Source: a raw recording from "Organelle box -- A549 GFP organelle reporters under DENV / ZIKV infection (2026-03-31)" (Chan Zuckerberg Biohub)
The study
Live A549 human lung adenocarcinoma cells, each well carrying one GFP-tagged organelle marker, are imaged in 3D every 6 h on a spinning-disk confocal, under dengue virus, Zika virus or no infection (two uninfected wells). For this marker there are 9 dengue, 9 Zika and 17 uninfected fields.

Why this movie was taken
It is one of many fields collected to follow organelles during infection, and was not chosen for what it shows. This well received dengue virus. Two grey panels show the same field: left, GFP-tagged EEA1, a marker for early endosomes; right, label-free phase, one plane. No channel reports which cells are infected. There are 4 frames, at 0, 6, 12 and 18 h after the first; filming began a few hours after virus was added, dose not given. Scale 0.352 µm per pixel. GFP is a maximum projection that may not span the whole cell depth, reduced in size and shown at gamma 0.7 with fixed contrast; the brightest parts can saturate. Bleaching, drift and focus are uncorrected. Cells can move, divide or detach unseen between frames. Fields of one well may overlap and are not independent replicates.

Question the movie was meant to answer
Do the EEA1 signal's distribution and brightness, and the cells' shape and number, change over 18 h in a dengue-exposed well, and does any change differ from uninfected or Zika wells?

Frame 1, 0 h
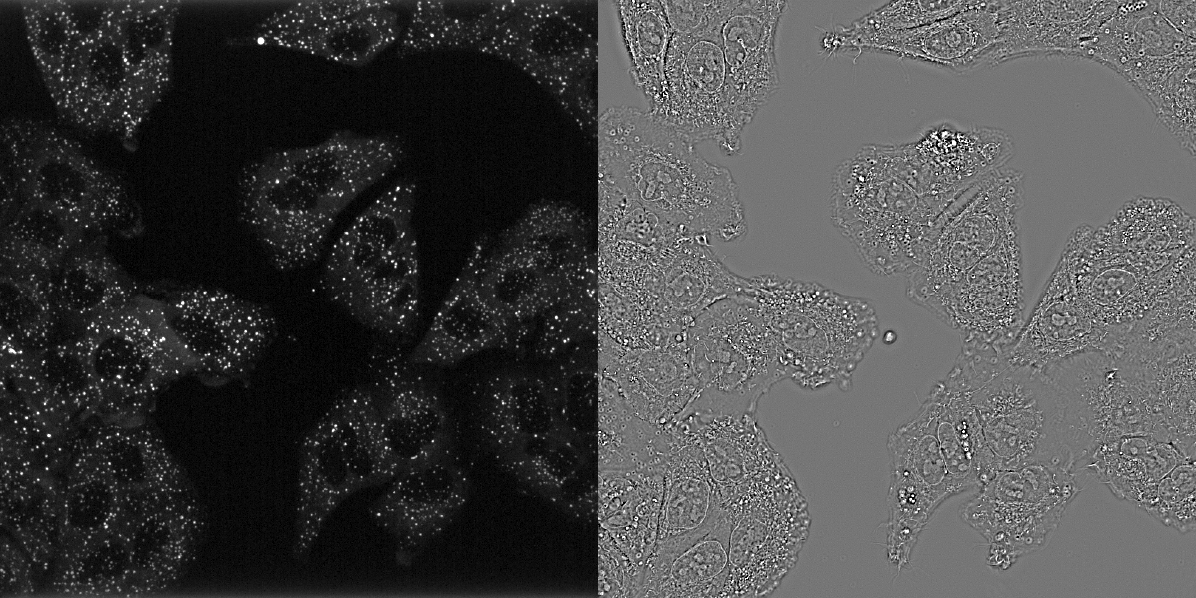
These A549 cells are running ordinary endocytic traffic, in which vesicles pinched off the plasma membrane deliver cargo to early endosomes for recycling or passage toward lysosomes. EEA1 is recruited to those endosomes by Rab5 and the lipid PI3P, and tethers them so that they can fuse; unbound EEA1 stays in the cytosol. Here the tagged protein marks hundreds of separate puncta through the cytoplasm over a faint cytosolic haze, leaving the nuclei dark. In most cells puncta reach the margins without one dominant perinuclear cluster. One cell of the left island, behind its protruding tip cell, has stronger haze and already groups its puncta on one side of a lobed nucleus, with a nearly punctum-free sector beyond them. Such differences between neighbours probably reflect uneven expression, cell thickness or polarity.

Dengue is known from other work to enter by endocytosis; in monkey kidney cells 80% of fusions occurred in Rab7-positive late endosomes that had lost Rab5 (PMC2592694), and replication follows on ER membranes. The experiment asks whether infection later alters this compartment or the cells. Virus was added hours ago, so this is not a pre-infection baseline, and nothing identifies infected cells.

The cells are flat, spread and mostly in islands separated by open substrate, with clear nuclear outlines and nucleoli in phase. A few contain clusters of refractile granules, perhaps lipid droplets or vacuoles, and similar beads line the free edges of the tip cell and the lower left island. I see no widespread rounding or detachment.

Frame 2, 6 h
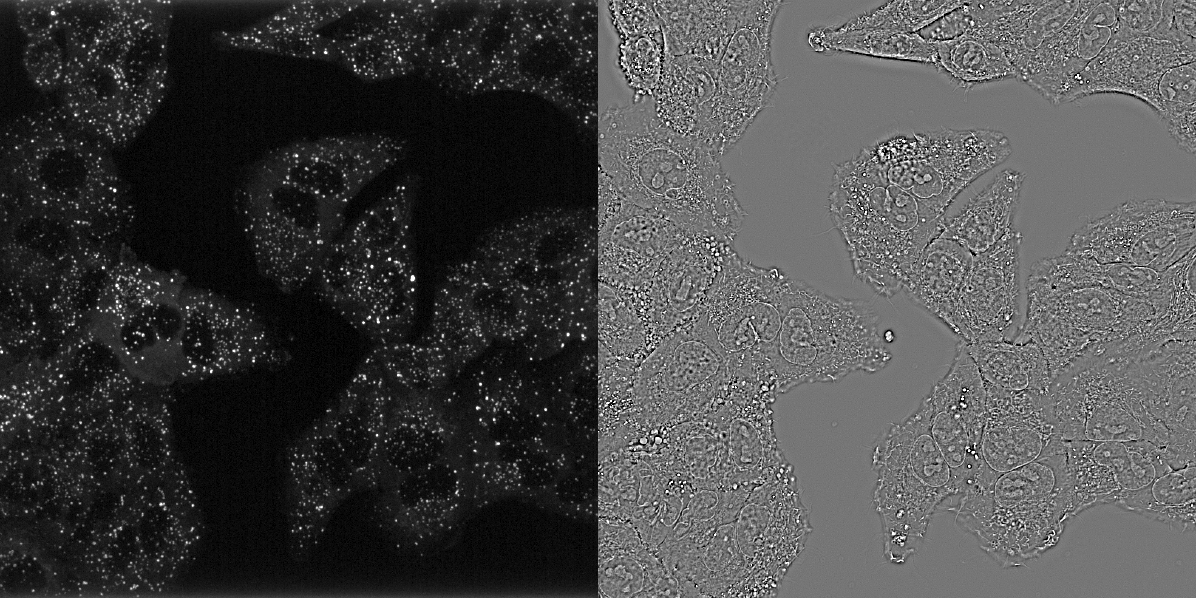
Early endosomes remain dispersed in most cells after 6 h: EEA1 still marks many small puncta out to the cell margins, at about the same density and contrast across the field as before (roughly 60 per 1000 µm² of cell), with no collapse around the nuclei. Puncta are somewhat sparser, not dimmer, in the lower left island, where crowding or thickness could matter. The hazy cell of the left island, which already grouped its puncta at 0 h, now has its lobed or paired nuclei close behind the pointed neighbour and its puncta behind and above them, with almost none on the opposite side. The asymmetry is therefore not new; what changed is its orientation relative to the nuclei. Motor-driven transport along microtubules, or repositioning of the nucleus and centrosome as the cell moved, probably shifted them; infection cannot be inferred from one cell.

The cells keep moving and spreading: the pointed neighbour tapers further into open substrate and loses most of its beaded edge, and cells at the lower right join more closely. The central triangular patch now shows three nuclei where two were clear, with distinct cell borders, perhaps after an unseen division. Refractile granules persist in the upper central cell and form bright clusters at contacts within the left island, though focus may contribute. I see no widespread rounding or loss, so the monolayer shows no overt cytopathic effect yet.

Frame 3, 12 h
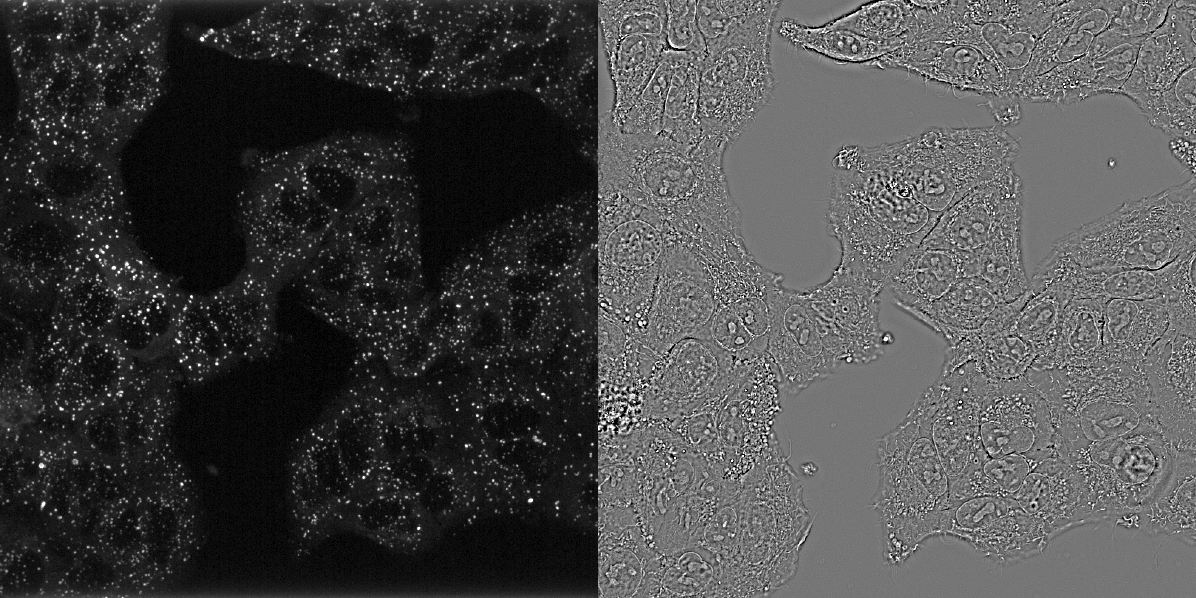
The A549 cells are closing the gaps between islands while their early endosomes stay dispersed. The left island's pointed neighbour now meets the upper central cell across a concave bridge of cytoplasm, the cleft inside the central patch has closed to a cell border, and the patch meets the right island along a longer contact at the base of the gap between them. Protrusion and new cell-cell adhesion probably drove this. Two nuclei now lie where the pointed neighbour had one, and the lower central island has six where it had four, suggesting unseen divisions, though migrating cells could also explain some of them.

The hazy cell, recognisable by its cleft or paired nuclei, keeps its EEA1 asymmetry, but its puncta are now strung from beside the nuclei back along the island's margin. The brightest of them remain brighter than those across the field, as they were at 6 h, so these frames give no clear sign of new endosome fusion.

Refractile granules persist in the upper central cell, and a densely granular cell appears at the left edge with blurred EEA1 haze, perhaps stressed or thicker. A rounded body about 14 µm across at the lower right overlaps a still-visible nucleus and could be a dying, dividing or engulfed cell. These are isolated changes; widespread cytopathic effect is still absent, and none can be assigned to dengue.

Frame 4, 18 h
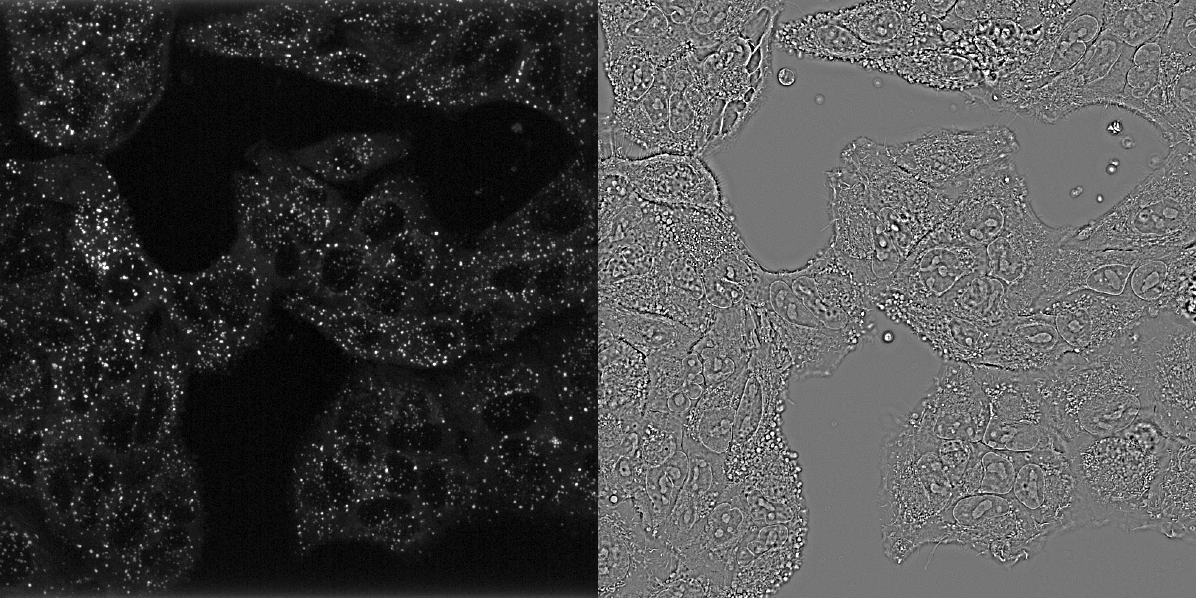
The hazy A549 cell keeps concentrating early endosomes: the EEA1 puncta strung back from its nuclei at 12 h now form a denser patch, about 14 by 25 µm, beside the cleft nucleus. The step is modest, because much of this group was already there. Transport toward the microtubule-organising centre, or crowding as the cell changed shape, could do this. Elsewhere EEA1 puncta stay mostly dispersed, though they have thinned progressively in the lower left island, where more nuclei are now packed.

The islands keep remodelling. The central patch and right island, already in contact, fill more of the gap between them behind a concave margin. A gap opens between the upper and middle left island where a flat cell has drawn in: fine threads, probably retraction fibres, span the space, its edge is thick, and haze now covers its previously dark nucleus. Contraction or lost adhesion would explain this; rounding toward mitosis is possible. Next to the gap, large clear pockets line the upper island's free edge, perhaps vacuoles or spaces between overlapping cells.

Refractile granules now crowd cells in the upper strip and thicken again along the left island's lower margin, where they were also abundant at 0 h, but have faded in the upper central cell. They may be lipid droplets, vacuoles or small surface blebs; focus also matters. At the lower right, a nucleus-sized granular area and a smaller dark body replace the rounded one, its fate unclear. Small floating bodies appear, but most cells remain attached. Nothing here identifies which cells are infected.

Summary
In A549 cells, endocytic vesicles deliver cargo to early endosomes, where Rab5 and PI3P recruit EEA1 to tether membranes for fusion; microtubule motors set where those endosomes sit. At 0 h, EEA1 marked hundreds of puncta dispersed through flat cells in separate islands, with brightness varying between neighbours. This pattern largely held at 6, 12 and 18 h. The clearest exception was a hazy cell of the left island. Its puncta were already grouped beside a lobed nucleus at 0 h, lay to one side of it at 6 h, were strung along the island's margin at 12 h, and formed a denser patch at 18 h. The cleft or paired nuclei make it probably the same cell throughout.

The cells meanwhile migrated, spread and probably divided. The pointed cell bridged to the central patch by 12 h, and that patch, already touching the right island, filled more of the gap between them by 18 h. A flat left-island cell drew in by 18 h, opening a gap crossed by thin threads. Refractile granules came and went locally and were most widespread at 18 h. Most cells remained attached.

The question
This movie answers partly. EEA1 stayed dispersed in most cells, at about 60 puncta per 1000 µm² of cell at 0, 6 and 12 h and 55 at 18 h, with no obvious field-wide brightening or collapse; the lower left island thinned more. Bleaching, focus and thickness prevent a firm claim about brightness. Cell cover rose from about 70% to 81% of the field, and visible nuclei from roughly 40 to 60 (counted by eye, uncertain by several), so cells divided, moved in, or both.

Compared with two uninfected and two Zika fields and one other dengue field, nothing here is clearly dengue-specific. Cover rose in all of them. Local EEA1 concentrations as strong, relative to the rest of the field, occurred in both uninfected fields. Punctum density slipped in both dengue fields (60 to 55; 56 to 50) and rose in the uninfected (45 to 51; 47 to 59) and Zika fields (52 to 58; 54 to 66), but starting densities differed, and five comparison fields from four wells cannot separate infection from crowding, focus or well. Granules rose here and in both Zika fields, but hardly in the other dengue field or either uninfected one. Infected cells are unmarked and there is no pre-infection frame.

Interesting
1. Early endosomes stay concentrated on one side of the nucleus in a hazy left-island cell while most neighbours disperse theirs (0 to 18 h). Dynein-driven transport or cell polarity could do this, as could high EEA1 expression, which clustered endosomes in COS7 cells (PMC3673817) and would fit the strong haze. The asymmetry is clear and probably one cell's; its cause is unknown, and comparable hotspots without virus argue against needing infection. Test: image every few minutes with centrosome and microtubule labels, then stain for dengue NS3 or double-stranded RNA.

2. Refractile granules fade from the upper central cell but crowd the upper strip by 18 h, and along the left island's lower margin they are abundant at 0 h, sparse at 12 h and abundant again at 18 h. They could be lipid droplets, vacuoles or surface blebs. Redistribution is fairly certain; identity is not, since focus matters. Test: BODIPY and LAMP1 labelling with viral staining, compared with uninfected wells.

3. A rounded body about 14 µm across appears within the lower-right island at 12 h, and a granular area with a smaller dark body takes its place at 18 h. Mitosis, death or cell-in-cell engulfment are possible; confidence is low. Test: faster 3D imaging with membrane, DNA and caspase reporters.

